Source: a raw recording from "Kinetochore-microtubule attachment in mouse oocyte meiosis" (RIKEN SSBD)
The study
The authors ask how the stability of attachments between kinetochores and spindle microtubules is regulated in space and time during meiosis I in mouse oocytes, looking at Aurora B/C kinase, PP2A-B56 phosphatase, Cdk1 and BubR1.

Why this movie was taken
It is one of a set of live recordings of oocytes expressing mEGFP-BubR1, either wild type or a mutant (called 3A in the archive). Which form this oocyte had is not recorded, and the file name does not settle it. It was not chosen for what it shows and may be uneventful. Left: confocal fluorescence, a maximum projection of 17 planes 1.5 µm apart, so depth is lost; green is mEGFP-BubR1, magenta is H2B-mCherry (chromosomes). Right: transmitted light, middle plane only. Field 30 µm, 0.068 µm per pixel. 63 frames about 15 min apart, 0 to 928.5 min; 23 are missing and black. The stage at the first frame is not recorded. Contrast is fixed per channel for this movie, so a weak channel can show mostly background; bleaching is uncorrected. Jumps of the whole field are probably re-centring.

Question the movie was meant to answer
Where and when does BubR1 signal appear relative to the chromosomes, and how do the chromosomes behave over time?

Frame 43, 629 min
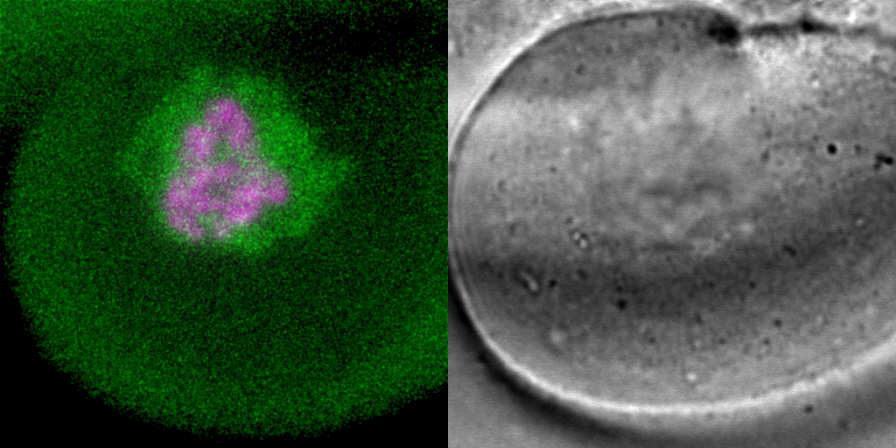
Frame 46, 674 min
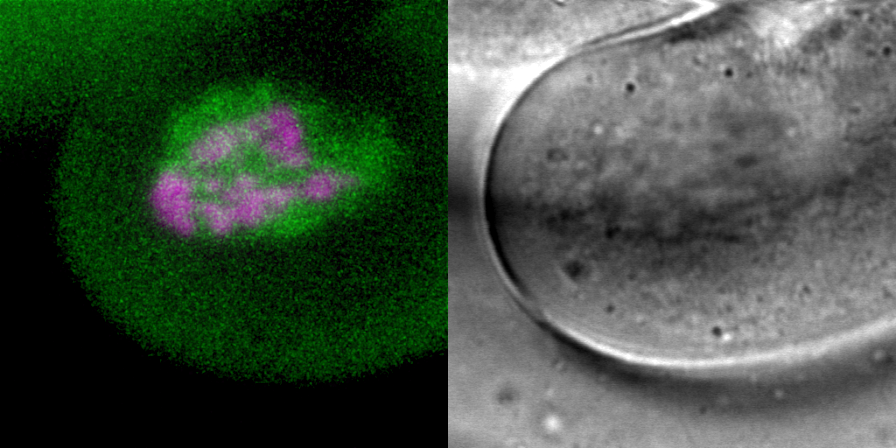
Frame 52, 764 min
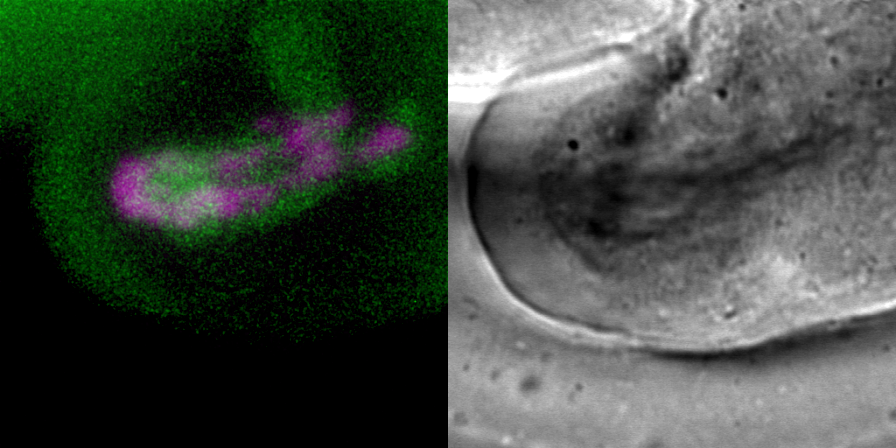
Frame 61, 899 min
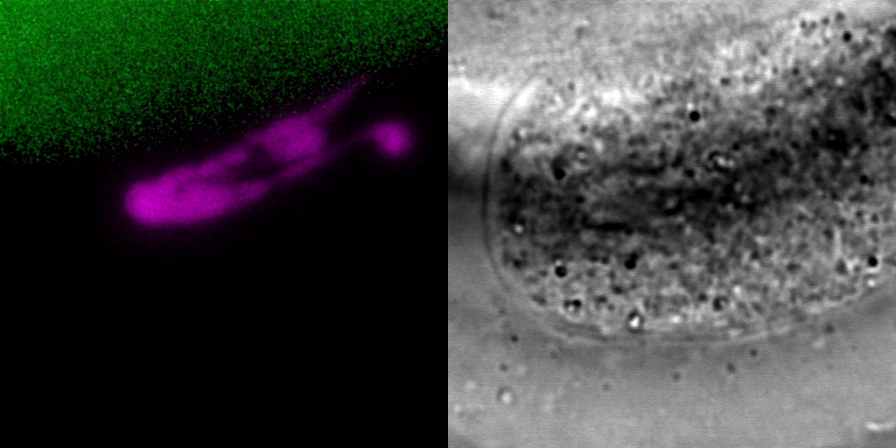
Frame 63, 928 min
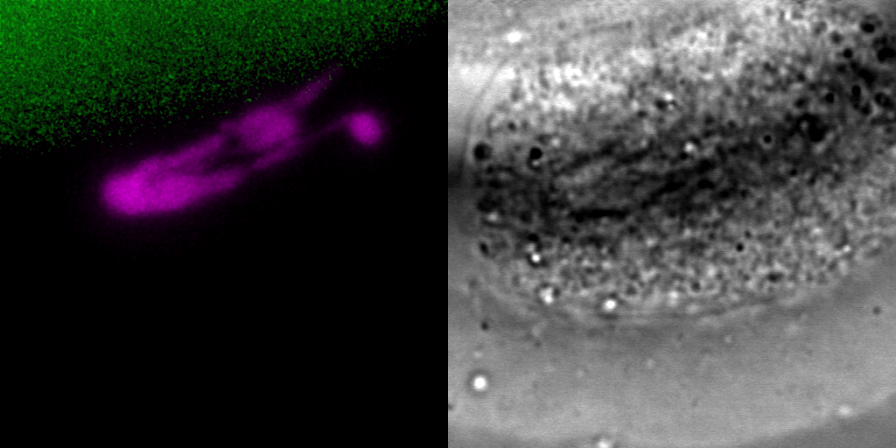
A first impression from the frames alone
Two chromatin-free BubR1 domains grow on opposite sides of the stretched chromosomes, possibly one ring seen edge-on. Seen: an upper soft domain is present at 764 min and rounder at 794 min. At 839 min it is larger, and a second domain lies across the chromatin on the other side; the knot between them also carries BubR1. They have no H2B, while most of the surrounding cytoplasm has lost BubR1. The notes show that the upper one overlies granules, so clear cytoplasm does not explain it. Inference: they may be ectopic asters or spindle domains, sealed membrane compartments retaining protein, protein aggregates, or a torus around the chromatin that projects as two lobes. Their pairing about the knot is unexplained by ordinary polar-body decay.

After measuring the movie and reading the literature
Two green lobes in a dying polar body
In one mouse polar body, about 45 minutes before all its green-tagged BubR1 was gone, the remaining protein formed a two-lobed band across the stretched chromosomes, no brighter than the brighter cytoplasm of that cell had been earlier, so leftover cytoplasm or spindle material is the likeliest but untested cause.

What cannot be tested comes first. This is one polar body in one movie, with no tubulin, membrane or organelle marker, no z slices and no inert GFP control. None of the other three movies contains a failing polar body in its recorded frames from 24 on; L4 follows an intact one. Cause and repetition are therefore open.

In this polar body the chromosomes are first compact, with a broad mantle of BubR1. Over about four hours they are drawn into fused strands and summed green falls from 3873 to 790. By 899 min no green remains there, while chromatin and the adjoining oocyte stay bright. That suggests a dying, leaky cell, by inference.

Within this decline the lobes are real in 3 of 3 recorded frames from 824 to 854 min: 17-22 against 2-5 at chosen nearby dark spots, with the knot between them at 19-20. They are better described as a waisted band 12-13 µm long. Bleed-through is excluded.

The upper domain does not grow steadily; a strip on that side exists by 719 min and its area dips and recovers. The lower lobe appears between 794 and 824 min, across a missing frame and a re-centring. Whether it then grows depends on the threshold.

Compared by the same measure, the lobes lie within the cell's earlier cytoplasmic range (medians 11-23, 95th percentiles 16-28) and below its earlier perichromosomal zone (95th percentile 31-48). So strong concentration need not be invoked. Green zones flanking chromosomes are ordinary, 3 of 3 other movies, and organelle layers around the mouse spindle are published (PMC6959240). Leftover spindle-zone or organelle-poor cytoplasm is the likeliest account, about even odds.

Several measurements go against it. Summed green rose from 790 to 1140 as the lower lobe appeared, which retention alone does not predict. The oocyte also brightened 1.27-fold, so focus probably contributed, but not enough for the local contrast. The lobes exceed the median cytoplasm of the preceding hours, and granules overlie the upper one, though in one plane.

A fragment or infolding is the main rival; a small re-formed spindle is the most novel reading, with no fibres or kinetochore foci in support. The maximum projection could superimpose separate depths, make unrelated patches look paired about the knot, and make bar, disc and ring look alike; fixed display contrast and smoothing soften edges. It could not create the green itself.

The source paper was not available; its abstract does not mention this. What remains new is a shape seen once in a dying cell, of low interest.

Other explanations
1. Cytoplasmic fragment, bleb or infolding of the polar body, possibly sealed (about 25%). For: a notch in the outline near the band at f52-56, judged by eye; granules in the upper lobe; sudden arrival of the lower lobe. Lower-lobe edges are 1.6-2.1 µm (10-90%), the cell edge 0.6-1.4 µm. Against: the earlier perichromosomal mantle has an edge of 1.4 µm, so sharpness does not prove a membrane; upper-lobe edges are 3.2-3.5 µm; no membrane line follows the lobes.
2. A small spindle-like domain re-formed around the knot (about 12%). For: lobes on opposite sides, about 12-13 µm axis, resemblance to L17 f54 and L4 f25, and the rise in green after f54. Against: no fibres, no kinetochore foci seen, fused stretched chromatin, a failing cell.
3. Change of focus or sampled depth between f54 and f56 bringing an existing structure into the stack (about 8% as the main cause; likely contributor). For: re-centring and field-wide brightening. Against: the stack spans about 24 µm, and a strip on the upper side was already visible.
4. Torus (about 3%). Untestable in a maximum projection; the continuous band fits a bar, disc or ring.
5. Aggregates (about 2%). Against: soft, dim, several µm wide, lost with the other green.
Bleed-through is excluded.

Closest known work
Nearest opened: PMC6959240 (passages read): an ER-like vesicle layer outside the mouse meiosis I spindle, surrounded by mitochondria. Same: organelles arranged round the spindle. Different: live oocyte, no BubR1, no polar body. PMC10899211 (passages read): the membrane-less liquid-like spindle domain of mammalian oocytes; BubR1 is not named in the passages read. PMC3179692 (passages read): polar bodies are destined for degeneration; no late protein pattern described in the passages read. PMC7072534 and PMC7363986 (passages read): the source's kinetochore results. PMC5770883 (not opened; abstract): BubR1 acetylation. What is left as new: only the two-lobed shape of remaining BubR1 in one failing first polar body.

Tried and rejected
Bleed-through: rejected. Steady growth of upper lobe: rejected; lower-lobe growth: depends on threshold. Monotonic loss of green: fails, sum rises 790 to 1140 at f54-56. My earlier wording that lobes were half or less of the former mantle, and no brighter than ordinary cytoplasm, was too strong and is corrected with a like-for-like measure. Edge sharpness: inconclusive. Transmitted roughness: single plane, inconclusive. Shell-enrichment measure: not specific to lobes, unused. Ring: untestable. First alignment script failed, redone.

